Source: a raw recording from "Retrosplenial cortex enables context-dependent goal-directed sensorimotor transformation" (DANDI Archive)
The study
Thirsty head-fixed mice learn to lick for water within 1 s of a 3 ms whisker deflection, but only while one of two background noises plays (alternating every 20 trials); licking after a tone is always rewarded. The authors ask how context changes the flow of cortical activity from sensation to movement.

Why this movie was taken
One of many sessions imaging the left dorsal cortex through the cleared skull, in calcium-indicator or control mice. Here, awake mouse RD056, GCaMP6f in layer 2/3 excitatory neurons (line inferred); brighter means more population calcium, but blood volume also alters brightness. One dF/F panel, each pixel's 25th percentile in the clip subtracted, -1.0% (black) to +3.6% (white); no haemodynamic, motion or bleaching correction. Anterior right, lateral up, midline along the bottom; top right corner is outside the brain. Single cells are not resolved. 200 frames, 0-29.85 s, each averaging 15 raw frames (0.15 s). Approximate atlas positions (x, y %): whisker S1 (36,42), whisker S2 (34,26), whisker M1/M2 (70,81), tongue/jaw M1 (74,52), retrosplenial (43,90). Events: 2.9 s whisker deflection in pink noise (not rewarded); 13.2 s no-stimulus trial; 23.6 s no-stimulus trial in brown noise (whisker rewarded). No lick responses logged; other movements not listed.

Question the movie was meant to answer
Does cortical fluorescence change around the whisker deflection or at other times, and if so where and when?

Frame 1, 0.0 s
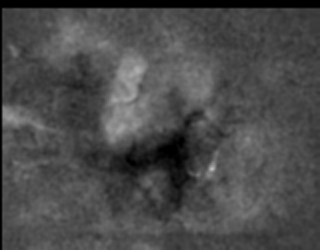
The dorsal cortex is a sheet of connected sensory and motor areas, here reported by GCaMP6f in layer 2/3 excitatory neurons. When these cells fire, calcium entering through voltage-gated channels brightens the indicator, and each pixel sums many cell bodies and much neuropil. From other work, a whisker deflection travels through brainstem and thalamus to whisker S1, then within tens of milliseconds to whisker S2 and whisker motor cortex. Learning and context can change whether that activity leads to licking. The deflection at 2.9 s probes this pathway in the unrewarded noise; the two later no-stimulus trials show what cortex does on its own.

Nearly three seconds before the deflection, the cortex is already unevenly active. An elongated patch in and just anterior to whisker S1 is raised, with a weaker one further anterior in lateral somatosensory cortex, while cortex medial to them, probably limb sensorimotor territory, is well below its reference level. Whisker motor cortex is only slightly raised. The patches probably reflect ongoing population activity, perhaps from whisking or facial movement, which is not listed. Thin branching lines follow vessels, so blood volume or slight brain movement also contributes, and could deepen the medial trough.

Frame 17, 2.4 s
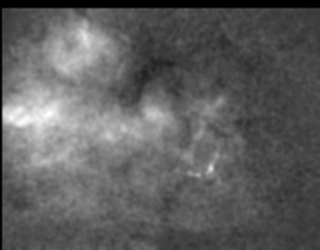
The cortex passes through a spontaneous cycle of activation, quieting and renewed activity before the whisker is touched. By 0.5 s layer 2/3 activity has spread from the whisker S1 region into medial and frontal cortex. At 0.8 s it is still raised in anterior somatosensory and motor areas, including whisker motor cortex, while posterior cortex dims. Most somatosensory cortex then falls below reference by 1.2 s, staying deepest around anterior S1 at 1.7 s. From 2.0 s posterior cortex recovers first, with a brief focus in anterior S1 at 2.1 s. By 2.4 s probable visual and auditory areas are strongly raised, with weaker activity in medial whisker S1 and a spot just anterior to it.

A body or facial movement probably drove the first rise: the anterolateral brain edge darkens at 0.5-0.9 s, as it does in another session of this mouse when it moves to lick. Part of the broad frontal and medial brightening, including the rapid filling of the medial trough, may therefore be brain motion rather than calcium. The following dip fits falling activity plus delayed blood-volume increase. The deflection will therefore meet an uneven, changing baseline.

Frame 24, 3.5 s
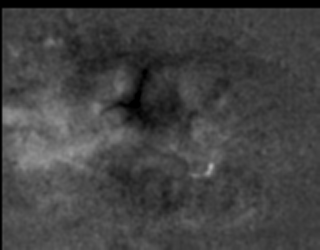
The deflection at 2.9 s lands on cortex already in motion, and the probable evoked response is small and confined to whisker sensory cortex. By 2.7 s the auditory-region activity is fading, while a strong patch has shifted back from anterior S1 to the medial edge of the whisker S1 region; this patch predates the touch. At 3.0 s two compact foci appear together, one in whisker S1 just posterolateral to the old patch and one near the whisker S2-S1 border. Each gains 0.8-0.9% dF/F in one frame, the largest step relative to its surroundings at either place in the whole clip, stays raised at 3.1 s and fades by 3.3 s. Paired whisker S1 and S2 foci are the known widefield response to a whisker deflection (PMC8285666), and both places brightened at the same delay in another session of this mouse, so layer 2/3 cells driven by touch are the likeliest source, although one trial cannot exclude coincidence. A fainter lateral patch further anterior brightens one frame before them, so it is probably not relayed from them and may reflect facial movement. Whisker and tongue/jaw motor cortex show no clear rise.

By 3.5 s most of this activity has subsided, leaving a residue in posterior-medial cortex. Anterior S1 sinks below reference, probably from reduced firing, with a dark branching line that is probably a vessel.

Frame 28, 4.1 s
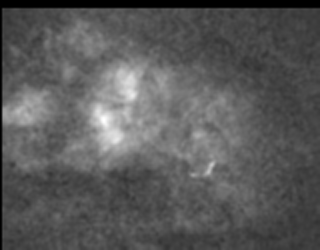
A second, larger activation reaches whisker cortex about 1 s after the touch, too late to be the direct sensory response. From 3.6 s layer 2/3 activity strengthens along a band from posterior-medial cortex to the medial edge of whisker S1. Its centre of activity then moves anterolaterally: the posterior end fades as whisker S1 and the S2 border light up at 3.9 s. By 4.1 s they hold three compact foci, brighter than the touch-locked border spot at 3.0-3.1 s. Medial cortex dims, a separate posterior patch, probably visual cortex, stays active, and frontal activity around tongue/jaw motor cortex is weak and diffuse.

Renewed whisking feeding touch and movement signals back to S1 is a plausible cause; a spontaneous wave or delayed effect of the deflection could look similar. The dark anterior S1 trough largely fills within half a second, fast for blood clearance, so reduced firing or slight brain movement probably contributed more than extra blood.

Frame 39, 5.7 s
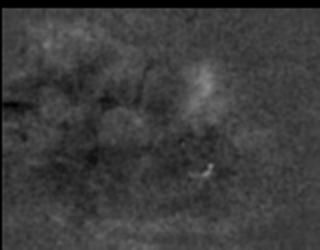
The activation that followed the touch stops travelling anterolaterally and concentrates in two hubs, then collapses. By 4.3 s the lateral whisker S1/S2 focus weakens while the two medial foci merge into a patch at the medial edge of whisker S1, bright enough to reach the top of the scale. Probable visual cortex strengthens and spreads toward it by 4.7-4.8 s. Both hubs stay raised for about half a second or more, so layer 2/3 cells probably keep firing rather than the indicator merely decaying. This argues against a single wave passing through; shared arousal or movement-related input is plausible.

By 5.4 s both hubs are fading, and by 5.7 s much of posterior and whisker cortex is below reference. Reduced firing probably contributes, as does delayed blood inflow: sharp vessel-like lines darken from 4.7 s, though brain movement could also do this. Meanwhile anterolateral S1, probably orofacial, rises from a trough at 4.7-4.8 s to become the main active site, perhaps through facial movement.

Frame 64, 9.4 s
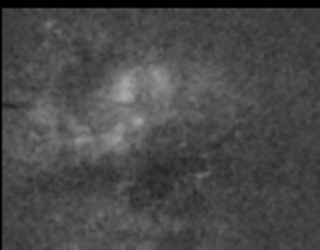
With no stimulus delivered, the cortex goes through another activation-and-suppression cycle, larger than the touch-locked response. The orofacial focus is gone by 6.3 s, while probable auditory cortex and a spot at the anteromedial edge of whisker S1 are active. By 6.9 s activity is broad, peaking in and just anterior to whisker S1 and weakly including medial frontal cortex; arousal or unlisted movement could drive it. Within 0.15 s the peak passes medially into limb S1, as anterior S1 collapses.

At 7.5 s a deep, rounded trough sits where the 6.9 s peak was, with activity left around it. Layer 2/3 firing there probably drops below its usual level, through local inhibition or lost input. Blood inflow after the burst may deepen the trough: in a GFP mouse, which reports no calcium, dark patches at least as deep appear over sensorimotor cortex. Those last about 3 s, however, whereas this trough refills within about half a second of its deepest point and has a smooth outline unlike a vessel.

Activity then occupies a strip from probable auditory cortex along posterior whisker S1 (8.2 s), spreads across somatosensory cortex (8.9 s), and breaks into foci around whisker S1 by 9.4 s, as auditory cortex quiets and medial sensorimotor cortex stays low.

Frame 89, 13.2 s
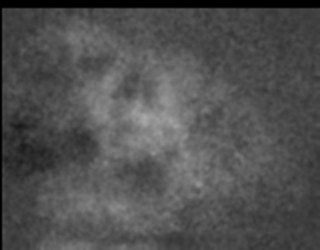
With still no stimulus, the cortex produces one of its largest events so far, passing from sensory to frontal areas within about 1.3 s. It follows a smaller cycle: whisker S1, the S2 border and anterior S1 brighten together at 9.8 s and collapse by 10.2 s. At 10.7 s layer 2/3 activity concentrates in anterolateral S1, probably orofacial, while whisker S1 and medial sensorimotor cortex drop toward the bottom of the scale around it. Lateral inhibition or withdrawn input could explain that surround. This first focus peaks at 10.8-11.0 s and is nearly gone at 11.1 s. At 11.3 s a separate focus ignites further anterior, around tongue/jaw S1, together with a patch at tongue/jaw motor cortex, and by 11.4-11.7 s activity has spread back over the first site. The face area thus fires twice, at neighbouring sites, rather than one focus sliding forward. Probable auditory and visual cortex brighten strongly too, while much of medial whisker S1 stays low. By 12.0 s these sensory hubs have faded and activity fills limb sensorimotor and motor cortex, reaching toward whisker M1/M2. An unlisted facial or forelimb movement with arousal is plausible.

At 12.6 s rounded troughs replace the orofacial and visual peaks. That delay suits blood inflow plus reduced firing; the orofacial trough mostly refills by 13.2 s, the visual one persists. The no-stimulus trial thus begins with moderate, patchy activity across somatosensory and medial posterior cortex.

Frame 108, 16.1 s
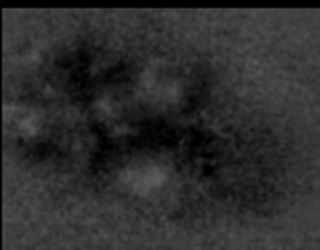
With no stimulus delivered, cortex still generates strong activity, first in probable auditory cortex and anterior S1. The auditory focus reaches the top of the scale at 13.7 s, but by 14.1 s it is gone and a compact focus burns further posterior, probably in lateral visual cortex. By 14.7 s broader, weaker activity fills visual cortex. This could be one travelling wave or hubs firing in turn. A rounded patch just anterior to whisker S1 persists, then expands at 15.2 s to include whisker S1, with bright foci; by 15.6 s its centre has moved anteriorly. Activity then jumps back: by 15.9 s whisker S1 and cortex just behind it, toward visual cortex, flare as compact foci while anterior and medial areas already sink. Renewed whisking or facial movement is plausible. This makes a touch-related origin for the second activation near 4 s less secure.

By 16.1 s that flare has collapsed within one frame, and most somatosensory cortex and much of motor cortex fall below reference, many areas to the bottom of the scale. Layer 2/3 firing probably drops broadly, with delayed blood inflow deepening it. Weak islands remain in S1 and in medial limb cortex, which was a trough at 13.2 s.

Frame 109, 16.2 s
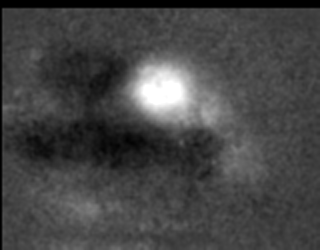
Anterolateral S1, probably its orofacial part, ignites within a single 0.15 s frame. Layer 2/3 cells go from a weak island of activity to a rounded focus whose centre exceeds the top of the scale, a rise of over 3%. Added blood would darken this tissue rather than brighten it, and the smooth, local shape is unlike the vessel-patterned brightening that movement produces in a GFP mouse, so this is very probably a synchronous burst of firing with calcium entry. Whisker S1, just posterior, is not recruited, which makes whisker input an unlikely cause; a brief facial movement or contact is plausible, or a spontaneous local burst.

Two weaker patches appear further anterior, flanking tongue/jaw motor cortex, as frontal cortex recovers from its trough. They suggest sensory and motor face areas engaging together, but the order is not resolved.

Low activity persists as a strip from posterior cortex through limb sensorimotor cortex, where the island seen at 16.1 s has faded. Most of this strip was already low before the burst, so lateral inhibition from the new focus cannot explain it all, which weakens that reading of the 10.7 s surround.

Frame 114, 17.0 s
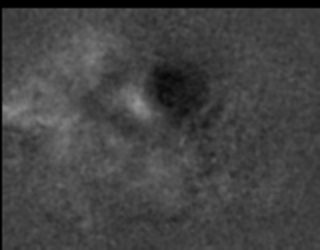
The orofacial S1 burst ends within about half a second, with the frontal face areas engaged throughout. The S1 focus stays at the top of the scale at 16.2-16.4 s and dims from 16.5 s. A neighbour just anterior and the patch near tongue/jaw motor cortex, both already rising with it at 16.2 s, are strongest at 16.4 s and remain visible at 16.6 s. Because the S1 focus exceeds the scale, its true peak is hidden, and no lead of S1 over motor cortex is resolved. A sensory-to-motor relay faster than a frame is plausible, as is a facial movement driving both areas. Rapid dimming fits GCaMP6f signal decaying after firing stops.

By 16.8 s the S1 focus is almost gone, and by 17.0 s a rounded trough covers its anterior part. Layer 2/3 firing probably falls below its usual level, with delayed blood inflow adding absorption, as at 12.6 s. A small focus grows beside it, at the anterior edge of whisker S1, so suppression is local. Meanwhile, limb sensorimotor cortex and probable auditory and visual cortex recover, suggesting renewed, weak activity.

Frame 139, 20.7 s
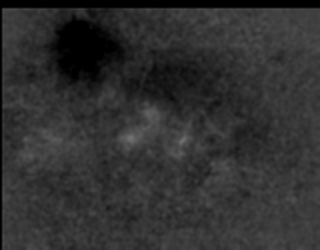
With no stimulus delivered, activity again passes from posterior cortex to sensory and then frontal face areas, over about 2.5 s. Probable visual cortex is active through 17.6 s while the orofacial S1 trough is at its deepest. That trough fills by 18.1 s, and by 18.9 s layer 2/3 activity spreads across somatosensory cortex as visual cortex drops below reference. At 19.5 s activity peaks just anterior to whisker S1. It weakens, then anterolateral S1 reignites at 19.8 s, gaining over 1% in one frame, and is joined at 20.0 s by a second focus nearer tongue/jaw S1. By 20.1 s only the more anterior focus remains, extending toward tongue/jaw motor cortex. This repeats the sensory-to-frontal sequence seen before 13.2 s, again with two neighbouring face sites firing in turn, so it may be a recurring pattern, perhaps tied to facial movement.

By 20.7 s the activation has collapsed, leaving weak foci in medial somatosensory cortex. A rounded trough at the bottom of the scale covers probable auditory cortex, which was only weakly active at 20.1 s. It formed within about 0.3 s and without a strong local burst, so blood inflow following local activity is an unlikely explanation; suppressed firing is likelier, though uncorrected movement or blood changes from elsewhere remain possible.

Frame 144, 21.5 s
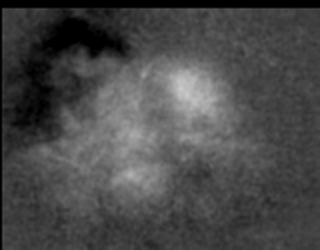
Still without a stimulus, cortex rebuilds activity from several foci and ends with another burst in anterolateral S1, probably orofacial. Layer 2/3 activity gathers in probable visual cortex and at the medial edge of whisker S1 by 20.9 s, and a more medial focus, perhaps trunk or parietal cortex, joins at 21.0 s. By 21.1-21.3 s these foci have widened and limb S1 and whisker S1 are raised. The anterior S1 trough shrinks from its edges and fills, and at 21.5 s the orofacial focus brightens sharply as the posterior patch fades. This posterior-to-anterior order repeats earlier cycles, but faster, and unlike at 16.2 s whisker S1 is active first. Recurrent excitation or arousal could drive it, as could a facial movement; whisker motor cortex shows no clear rise.

The auditory trough extends posteriorly while its medial side refills within about 0.3 s. Such quick remodelling favours shifting suppression of firing over blood volume alone.

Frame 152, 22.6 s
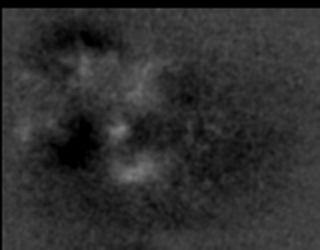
Activity moves back from the face area into whisker cortex, reversing the usual order. The orofacial S1 burst peaks at 21.8 s, with a weaker rise around tongue/jaw motor cortex peaking in the same frame, so sensory and motor face areas again engage together. As both fade from 21.9 s, a compact focus at the medial edge of whisker S1 sharpens, exceeding the top of the scale by 22.1-22.2 s. Layer 2/3 activity spreads around it into whisker S1 and medial limb or trunk cortex, with weaker, diffuse frontal activity. No touch was delivered, so whisking or recurrent excitation is plausible. The posterior-to-anterior pattern I proposed is therefore not a fixed route.

Between 22.2 and 22.5 s the activation collapses nearly everywhere, leaving the focus and a more medial patch as weak remnants. Such a fast fall suggests firing stopped almost together and the GCaMP6f signal decayed. By 22.6 s a deep trough lies just posterior, probably in visual cortex, where suppressed firing and blood inflow may combine. The auditory trough's lateral core outlasts the whole burst, showing that recruitment is selective.

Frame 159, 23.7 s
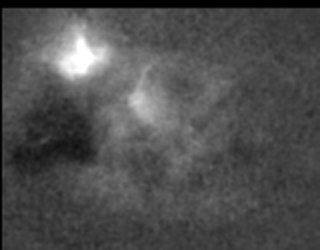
Probable auditory cortex swings from suppression to the strongest sustained activity nearby, beginning before the 23.6 s no-stimulus trial. Its layer 2/3 cells brighten weakly at 22.8 s beside the lateral trough, and by 22.9 s a focus has replaced that trough. It dips slightly at 23.1 s, passes the top of the scale at 23.4 s, still ahead of the trial, and keeps widening to 23.7 s. The reversal shows strong new firing, but a 2-3% calcium rise would also mask a lingering blood dip, so it does not settle what caused the trough. Continued growth implies sustained or repeated firing. The background noise changes from pink to brown somewhere between 2.9 and 23.6 s, so a noise switch could drive this; its time is not given, and similar auditory activity at 11.4 and 13.7 s leaves spontaneous activation equally possible.

Visual cortex largely recovers by 23.1 s, then falls again, with a trough reaching medial S1 at 23.4 s before retreating posteriorly. Meanwhile anterior S1 flashes briefly at 22.9 s, then anterior whisker S1 develops a growing focus from 23.4 s, and frontal cortex rises weakly and diffusely, without a distinct whisker motor focus. Thin lines there probably reflect vessels or slight movement.

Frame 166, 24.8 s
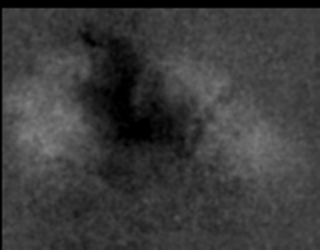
With no touch delivered, anterior S1 fires a burst whose peak moves into frontal face cortex in about half a second. The focus at the anterior edge of whisker S1 jumps past the top of the scale by 23.9 s, a local brightening that added blood could not produce. Cortex around tongue/jaw motor areas starts to rise in the same frame, but peaks only at 24.3-24.5 s, when the first site has already faded and the brightest activity lies in more anterior, probably orofacial, S1; the motor area is still faintly raised at 24.8 s. Onsets are thus unresolved, as at 16.2 s, whereas the peaks clearly progress from S1 forward. Facial movement is plausible. No lick was logged, so this motor activity does not by itself signal licking; whisker motor cortex forms no distinct focus.

Visual cortex rebounds from its trough by 24.3 s as auditory activity fades. Weaker activity then partly rings whisker S1, which has gone quiet. Between 24.6 and 24.8 s whisker S1 drops to the bottom of the scale, probably from lost firing, perhaps through inhibition. Delayed blood inflow may deepen it, but the abruptness and sharp-edged lateral dark spot suggest brain movement also contributes.

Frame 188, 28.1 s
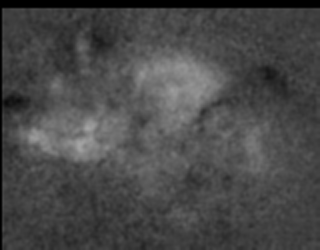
Under unchanged brown noise, as far as logged, probable auditory cortex fires again. Its focus builds from 25.1 s, comes near the top of the scale at 25.5-25.7 s, is weaker at 25.8 s and almost gone by 26.0 s. A noise switch is unlikely so soon after the 23.6 s trial, so this recurrence weakens that explanation for the 23.7 s peak and favours spontaneous or movement-linked activation. Whisker S1 has meanwhile refilled within about 0.3 s, and anterior S1 is active alongside auditory cortex from 25.1 to 25.7 s. Troughs appear on either side of it, in visual cortex and behind tongue/jaw motor cortex, where firing probably falls and blood absorption adds.

At 26.4 s layer 2/3 activity spreads moderately from orofacial S1 into tongue/jaw motor and limb cortex. The frontal part fades first: by 27.0 s compact foci occupy medial whisker S1 and visual cortex, and by 27.4 s a posterior focus dominates. Activity thus shifts backward again. By 28.1 s orofacial S1 and a posterior band are active together, which fits recurring hubs with shared input better than one wave. The sharp branching dark lines are probably vessels.

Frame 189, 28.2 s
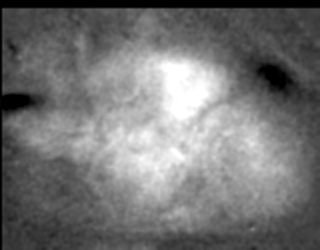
Somatosensory and motor cortex ignite together within a single 0.15 s frame, the broadest abrupt rise noted so far, over four seconds after the last logged trial. Orofacial S1, already moderately active, exceeds the top of the scale, while layer 2/3 activity jumps across limb sensorimotor cortex and frontal cortex around tongue/jaw motor areas. Whisker S1 and whisker motor cortex rise less, the latter without a distinct focus, and posterior cortex rises least, apart from about 1% in retrosplenial cortex.

Near-simultaneous recruitment of face and limb areas fits a sudden body and facial movement with arousal better than the slower spread between hubs seen earlier, though order within 0.15 s is unresolved. The brain itself almost certainly moved: two dark spots, at the posterior and anterolateral edges, deepen abruptly, and the same two edges darken in another session of this mouse when it moves to lick. In a GFP mouse such a movement alone brightens cortex on average nearly as much, but mainly along vessels and the midline and by only about 0.7% over face S1. Motion may therefore supply much of the diffuse rise, whereas the rise of over 2% in face S1 is probably mostly calcium.

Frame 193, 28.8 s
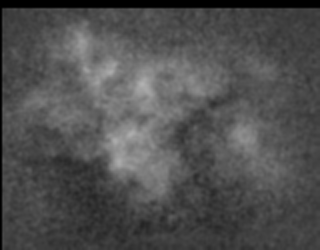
The burst resolves into a face-then-limb sequence before collapsing within about half a second. Orofacial S1 is already shrinking at 28.4 s as limb S1, probably including trunk cortex, exceeds the top of the scale. At 28.5 s the face focus has dimmed, but the limb focus, reaching the medial edge of whisker S1, stays bright. My last note's "ignite together" therefore holds for onset, not for peaks. A facial movement growing into a limb or postural one would fit, as would local spread through S1. The streak and posterior dark spot vanish by 28.4 s while limb cortex still brightens, but the anterolateral edge stays dark until 28.5 s, so the brain is probably still displaced. Motion may lift the whole field, yet it is unlikely to make a smooth limb focus of over 3%.

From 28.7 s the fall is broad, as expected when firing stops and GCaMP6f signal decays. Weak foci remain in limb S1, whisker S1, near auditory cortex and at tongue/jaw motor cortex; whisker motor cortex never forms one. A branching dark line widens between S1 and motor cortex, probably a vessel dilating after the burst, while medial posterior cortex sinks too.

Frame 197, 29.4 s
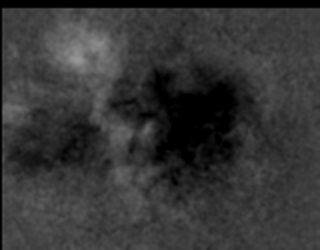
Suppression spreads from the border between S1 and motor cortex while activity fails almost everywhere else. Through 29.3 s the dark branching line widens into a patch over orofacial S1, where the face burst began, about a second after it. That gradual growth and delay suit blood inflow: in a GFP mouse, which reports no calcium, an equally dark sensorimotor patch develops over about a second after movement. By 29.4 s the trough has more than doubled in area at the bottom of the scale, taking in the rest of anterior S1 and adjacent limb and motor cortex up to the edge of tongue/jaw motor cortex. Its advancing posterior border, at whisker S1, falls by over 1% in one frame, about twice the fastest darkening of the GFP patch, so there layer 2/3 firing probably stops. Whisker S1, still weakly active at 29.3 s, is part of that fall, while islands persist in medial limb or trunk S1.

In that same frame probable auditory cortex rebounds to a rounded focus, a neuronal speed. With no logged stimulus, spontaneous or movement-linked firing is likely. Medial posterior cortex recovers, but probable visual cortex darkens, showing that suppression is selective.

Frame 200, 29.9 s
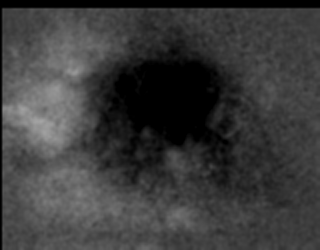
The suppressed zone shifts posterolaterally through S1 while visual cortex reactivates. From 29.4 to 29.9 s the trough becomes smooth and rounded, its centre moving by about 0.7 mm from orofacial S1 toward the anterior part of whisker S1 as its anteromedial side partly refills. It began over the face area that burst at 28.2 s, with a delay suiting blood inflow, and in a GFP mouse a trough at least as deep also drifts across sensorimotor cortex, so the shift does not by itself prove moving suppression. Reduced layer 2/3 firing probably adds to absorption, since the more strongly active limb S1 did not become the deepest part. The limb or trunk islands at the edge of whisker S1 fade too, while a small focus emerges more anteriorly.

Probable visual cortex, still dark at 29.6 s, begins recovering at 29.7 s and jumps to a broad active patch by 29.9 s, a neuronal speed, as auditory activity shrinks to a remnant. Medial posterior cortex rises more weakly.

The movie thus ends mid-cycle. Such unprompted swings are larger than the paired whisker S1 and S2-border foci at 3.0 s, which stand out only by their timing, place and compactness; more deflections would be needed to establish them as evoked.

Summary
The dorsal cortex works as a network of sensory and motor areas whose layer 2/3 cells share thalamic, recurrent and arousal input, so it stays active without a stimulus. GCaMP6f shows repeated cycles in which groups of areas activate and then fall below reference, within about 0.5-3 s. After the 2.9 s deflection, two small foci appeared together in whisker S1 and near the whisker S1/S2 border (3.0-3.1 s), followed by a larger activation at 3.9-4.3 s. Without logged stimuli, activity passed from sensory to frontal cortex at 10.7-12.0 s and 17.6-20.1 s, but moved back from face to whisker cortex at 21.8-22.2 s. Orofacial S1 burst at 16.2 s, probable auditory cortex peaked at 13.7 and 23.7-24.0 s, and face and then limb areas fired broadly at 28.2-28.5 s, with clear signs of body and brain movement. Deep troughs followed many bursts; the last covered anterior S1 at 29.9 s. Reduced firing probably causes part of this darkening, but blood absorption alone can be as deep, as a GFP mouse shows.

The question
The movie answers partly. Fluorescence clearly changes, mostly at times other than the deflection. The probable touch response is a pair of foci, in whisker S1 and at the S1/S2 border, each new at 3.0 s (0.8-0.9% in one frame), still raised at 3.1 s and fading by 3.3 s. They are the sharpest local steps at those places in the clip, match the known whisker S1 and S2 response (PMC8285666), and recur at the same delay in another session of this mouse. Whisker and tongue/jaw motor cortex showed no clear rise then. A patch at the medial edge of whisker S1 was already active at 2.7 s, and the 3.9-4.3 s activation is too late to be the direct response. Unprompted events (10.7-12.0, 13.7, 16.2, 22.2, 23.4-24.5 and 28.2-28.5 s) are larger, so one deflection cannot prove causation. With no brown-noise deflection, context effects cannot be judged.

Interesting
1. Rounded troughs form and shift within a few hundred milliseconds (7.5, 20.7, 29.4-29.9 s). They could be local silent states, perhaps driven by inhibition. But a GFP mouse, which reports no calcium, shows troughs at least as deep that last about 3 s and drift, so depth and movement prove nothing. The 7.5 s trough, which refilled within half a second, and the abrupt 20.7 s auditory one, which followed only weak activity, are the best neuronal candidates; confidence is low to moderate. Haemodynamic correction and simultaneous electrode recordings would test this.

2. Orofacial S1 bursts engage cortex near tongue/jaw motor areas without logged licks (16.2-16.6, 21.8, 23.9-24.5, 28.2 s), whereas whisker motor cortex forms no distinct focus. Onsets share a frame, though peaks ran forward at 23.9-24.5 s. This could reflect facial movements or a sensory-to-motor relay. I am confident of the pattern, not of its cause. Face and jaw video, then silencing orofacial S1, would separate these.

3. The same hubs recur in different orders, forward at 17.6-20.1 s and backward at 21.8-22.2 s. Flexible recruitment by arousal or movement seems likelier than one fixed travelling wave, but confidence is low. Many sessions with pupil and body tracking, plus faster imaging, could test it.

